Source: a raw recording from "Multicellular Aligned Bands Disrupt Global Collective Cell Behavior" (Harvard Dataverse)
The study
The authors confine primary pig aortic valve interstitial cells to circular collagen islands, nominally 400 µm across, microcontact-printed on ~20 kPa polyacrylamide gels, and study how the cells organise and behave collectively. Separate experiments cover untreated islands, time-lapses and calcium depletion.

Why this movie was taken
It is one of several islands imaged about daily while calcium was depleted with 1 mM EDTA, added from 24 or 48 h after seeding. EDTA binds calcium, which cadherin cell-cell adhesion needs. This island is in the 48 h group; addition is inferred to come just after frame 1, so frame 1 is probably before treatment. The group comes from the authors' slides, the dose from the paper, and the cell type is inferred. One panel, grey 20x phase contrast, no fluorescent marker; 0.70 µm per pixel, field 694 µm. Three frames: culture day 2 (0.0 h), day 3 (23.2 h) and day 4 (46.9 h). Single cells cannot be followed between frames; focus, contrast and position vary. Images were binned 2x2, evened for illumination and not registered. No untreated island is shown alongside.

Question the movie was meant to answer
Does the arrangement of cells on the island change over the two days after calcium depletion begins, and if so, how and where?

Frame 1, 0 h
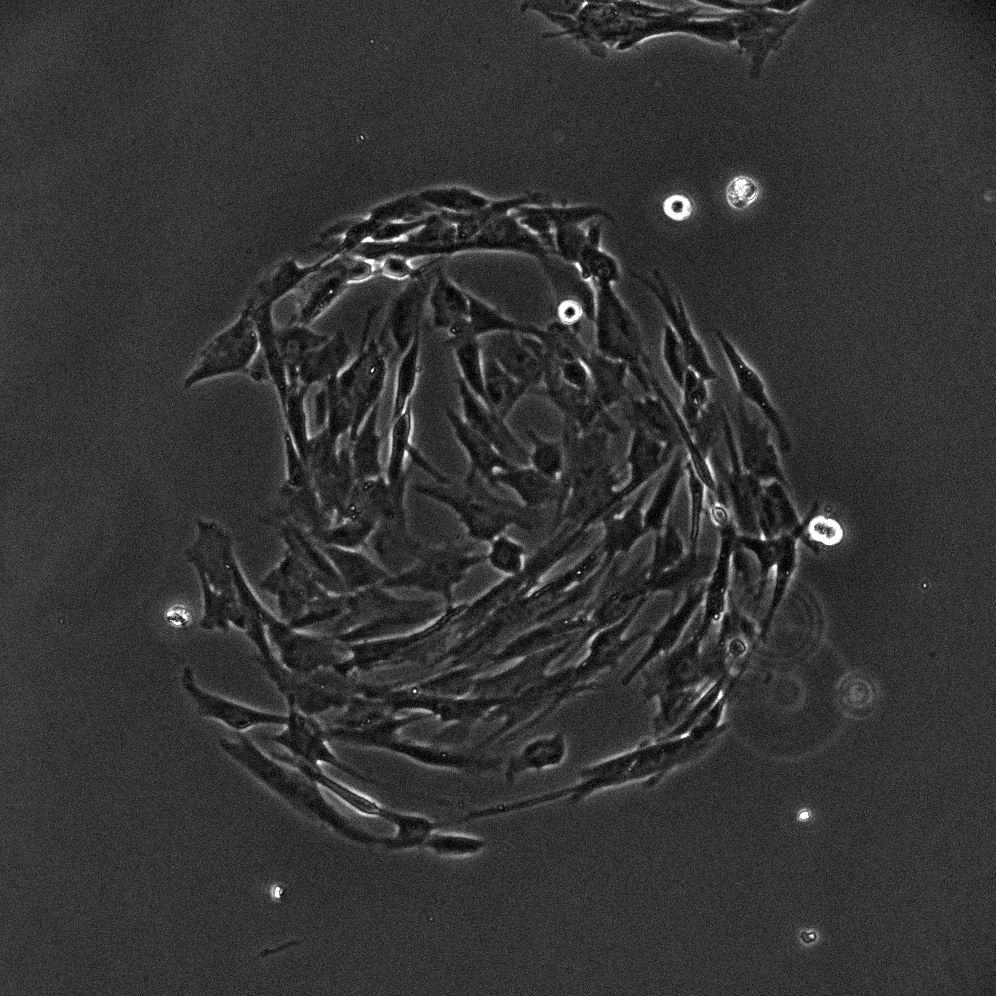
Valve interstitial cells are the fibroblast-like cells that maintain aortic leaflet matrix. Here integrins anchor them to a collagen disc, and the surrounding gel, lacking collagen, offers little to grip. Actomyosin stress fibres pull against the compliant substrate, while cadherin junctions, which need extracellular calcium, can pass that tension from cell to cell. In other confined spindle-cell cultures, the boundary and crowding guide elongated cells into circumferential alignment. EDTA will test how much of the arrangement depends on cell-cell adhesion, although chelation can also weaken integrin attachment, which needs divalent cations.

On day 2, probably before EDTA, the cells are well spread and already partly organised. Slender cells lie end to end along much of the rim, tracing the island's curve, which suggests boundary guidance. Deeper in, a broad band of nearly parallel cells sweeps across one half, whereas the centre holds shorter, polygonal cells with mixed orientations. The layer is not yet confluent: bare gaps lie just inside the rim and near the centre, and one flank is notched, so many contacts are narrow or absent. A bright, two-lobed round body at the edge may be a dividing cell, but two loosely attached cells would look similar.

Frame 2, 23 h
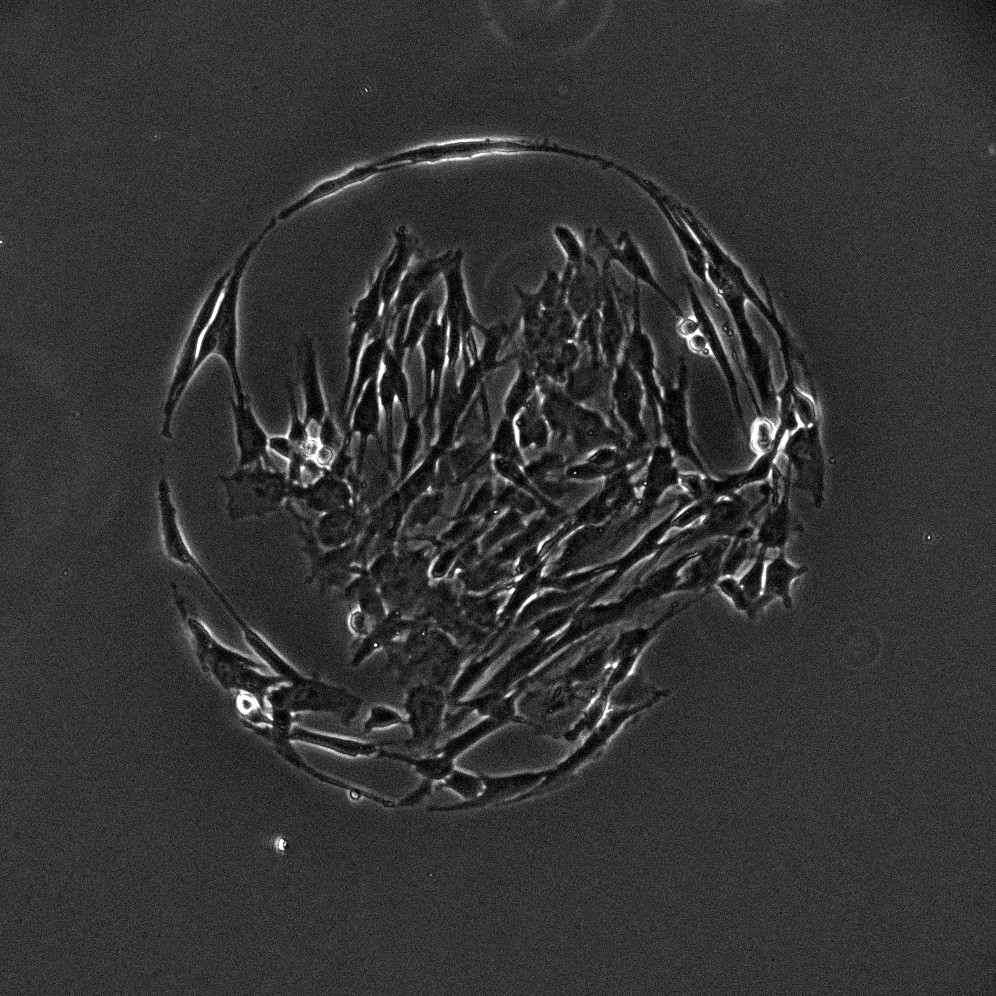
Roughly a day into the inferred EDTA exposure, the layer has opened between rim and interior. The outer footprint is about the same size (about 460 µm across), so the rim cells still hold the collagen edge, but the several-cell-thick arc on one side, about 40 µm deep before, is now a strand one cell wide. Rim cells have also stretched along the boundary where day 2 had a notch, leaving only a small break, while a different flank has opened. Inside the strand lies a bare crescent, about 60 µm across at the inner tips and twice that at the deepest indentation. The inner cells facing it lie mostly parallel to one another and point outward, nearly perpendicular to the thinned rim.

Weakened cadherin junctions could let contractile cells pull apart, and cell loss, migration or looser integrin grip could contribute. Sister islands in the same EDTA group stay closed at this age, so exposure alone does not explain the crescent; this island's gaps on day 2 may have predisposed it. Collective retraction can even require adhesion: fibroblast condensation needs both contractility and cell-cell adhesion (PMC8478414).

Cohesion is not abolished: inner cells remain clustered, and a few bridge to the rim. The diagonal band persists. Rim cells stay circumferential, as confined fibroblasts do under the calcium chelator EGTA (PMC8478414), so boundary guidance probably needs little side-to-side contact. Few cells are rounded, arguing against wholesale detachment.

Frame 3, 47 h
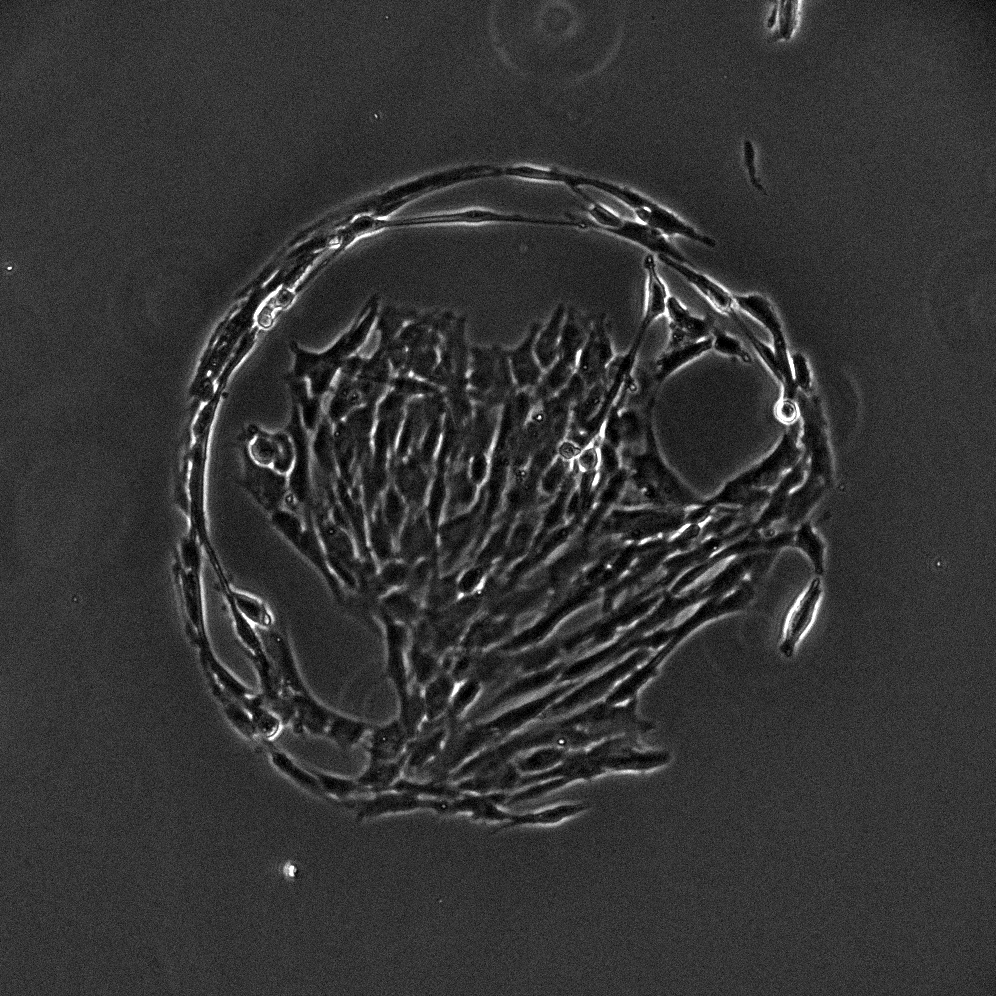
Between days 3 and 4 the cells consolidate into two connected populations instead of dispersing. At the rim, spindle cells now form a nearly continuous circumferential band. It is several cells and about 30 µm thick along part of the flank that was a broken strand, but still only about one cell wide along the rest of that arc, so the day-3 thinning has partly reversed. Division, migration along the collagen edge, or both could supply these cells.

The inner cells have packed side by side, closing many slits. Their long axes still point outward, now as a tidier fan from the base where they join the rim, and the diagonal parallel band remains. Their free edge has evened out rather than simply retreated: the foremost tips have drawn back about 35 µm from the thinned rim, while cells on the neighbouring flank have moved about 40 µm outward into an indentation. Smooth concave borders, including a rounded hole about 90 µm across where an open slit lay, suggest contractile tension carried across many cells. The flank that opened by day 3 stays notched.

Cohesion therefore persists or has recovered. Typical culture medium holds about 1.8 mM calcium, so 1 mM EDTA may leave enough for some cadherin binding. Sister islands in the same group remain nearly filled at this age, so the gap cannot be assigned to calcium loss alone.

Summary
Valve interstitial cells grip the collagen island through integrins and pull with actomyosin. Calcium-dependent cadherins can pass that tension between neighbours, while the collagen edge gives elongated cells a direction. On day 2 (0 h, probably before EDTA), the layer was already partly organised but not confluent. Spindle cells followed much of the rim, a parallel band swept across one half, and the centre was mixed.

By 23 h the rim and interior had separated across a bare crescent 60 µm or more wide, leaving one arc of rim about a cell wide. Rim cells had nearly bridged the day-2 notch, while another flank lost its rim cells. The inner cells stayed clustered and already pointed outward at the gap. By 47 h part of the thinned arc was several cells thick again, and the inner cells had packed into a fan joined to the rim mainly at its base and one side. The outer footprint barely changed (about 460 µm across), so edge anchorage largely held. The cells therefore reorganised rather than dispersing, with contraction, migration and division all possible contributors.

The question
Partly answered. The arrangement clearly changes: comparing 0 and 23 h shows the rim and interior separating, one flank closing and another opening, while 23 and 47 h show the rim partly thickening, the interior compacting and its free edge evening out, with tips drawn back in one place and cells advancing in another. The circumferential rim and the diagonal parallel band persist in all three frames. The change is thus mainly in how regions connect and in how the inner cells align, with no general loss of order.

The cause is not answered. Three sister islands in the same group (ROI14, ROI18 and ROI9) stay nearly filled through day 4 without such a crescent, so the inferred EDTA exposure alone does not produce it; sparse cover on day 2 may have contributed. There is no untreated island, EDTA timing is inferred, daily sampling hides the transition, and neither cadherin nor free calcium was measured.

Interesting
First, from 23 h many inner cells point outward, nearly perpendicular to the rim cells they face across the gap, and some nearby already lay that way at 0 h. Separation is probably not needed for this: in ROI14 and ROI18 inner cells also converge in fans on one stretch of rim although the layer is closed. I am confident of the pattern but not the cause; orientation maps of treated, calcium-restored and untreated islands would test it.

Second, much of the crescent stays bare for a day although rim cells remain beside it and inner cells fill part of one flank. Tension may hold the cells back, or the collagen there may have been removed or remodelled. The persistent gap is clear, but the reason is a guess. Collagen staining, with blebbistatin to relax myosin, could separate these.

Third, at 47 h a thin, straight strand spans the rim as a chord, and smooth arcs border the hole. This probably means cells or processes under tension, perhaps lifted off the gel; I am moderately sure of tension and unsure of lifting. Laser cutting would reveal recoil, and confocal imaging with traction microscopy would show where they attach.

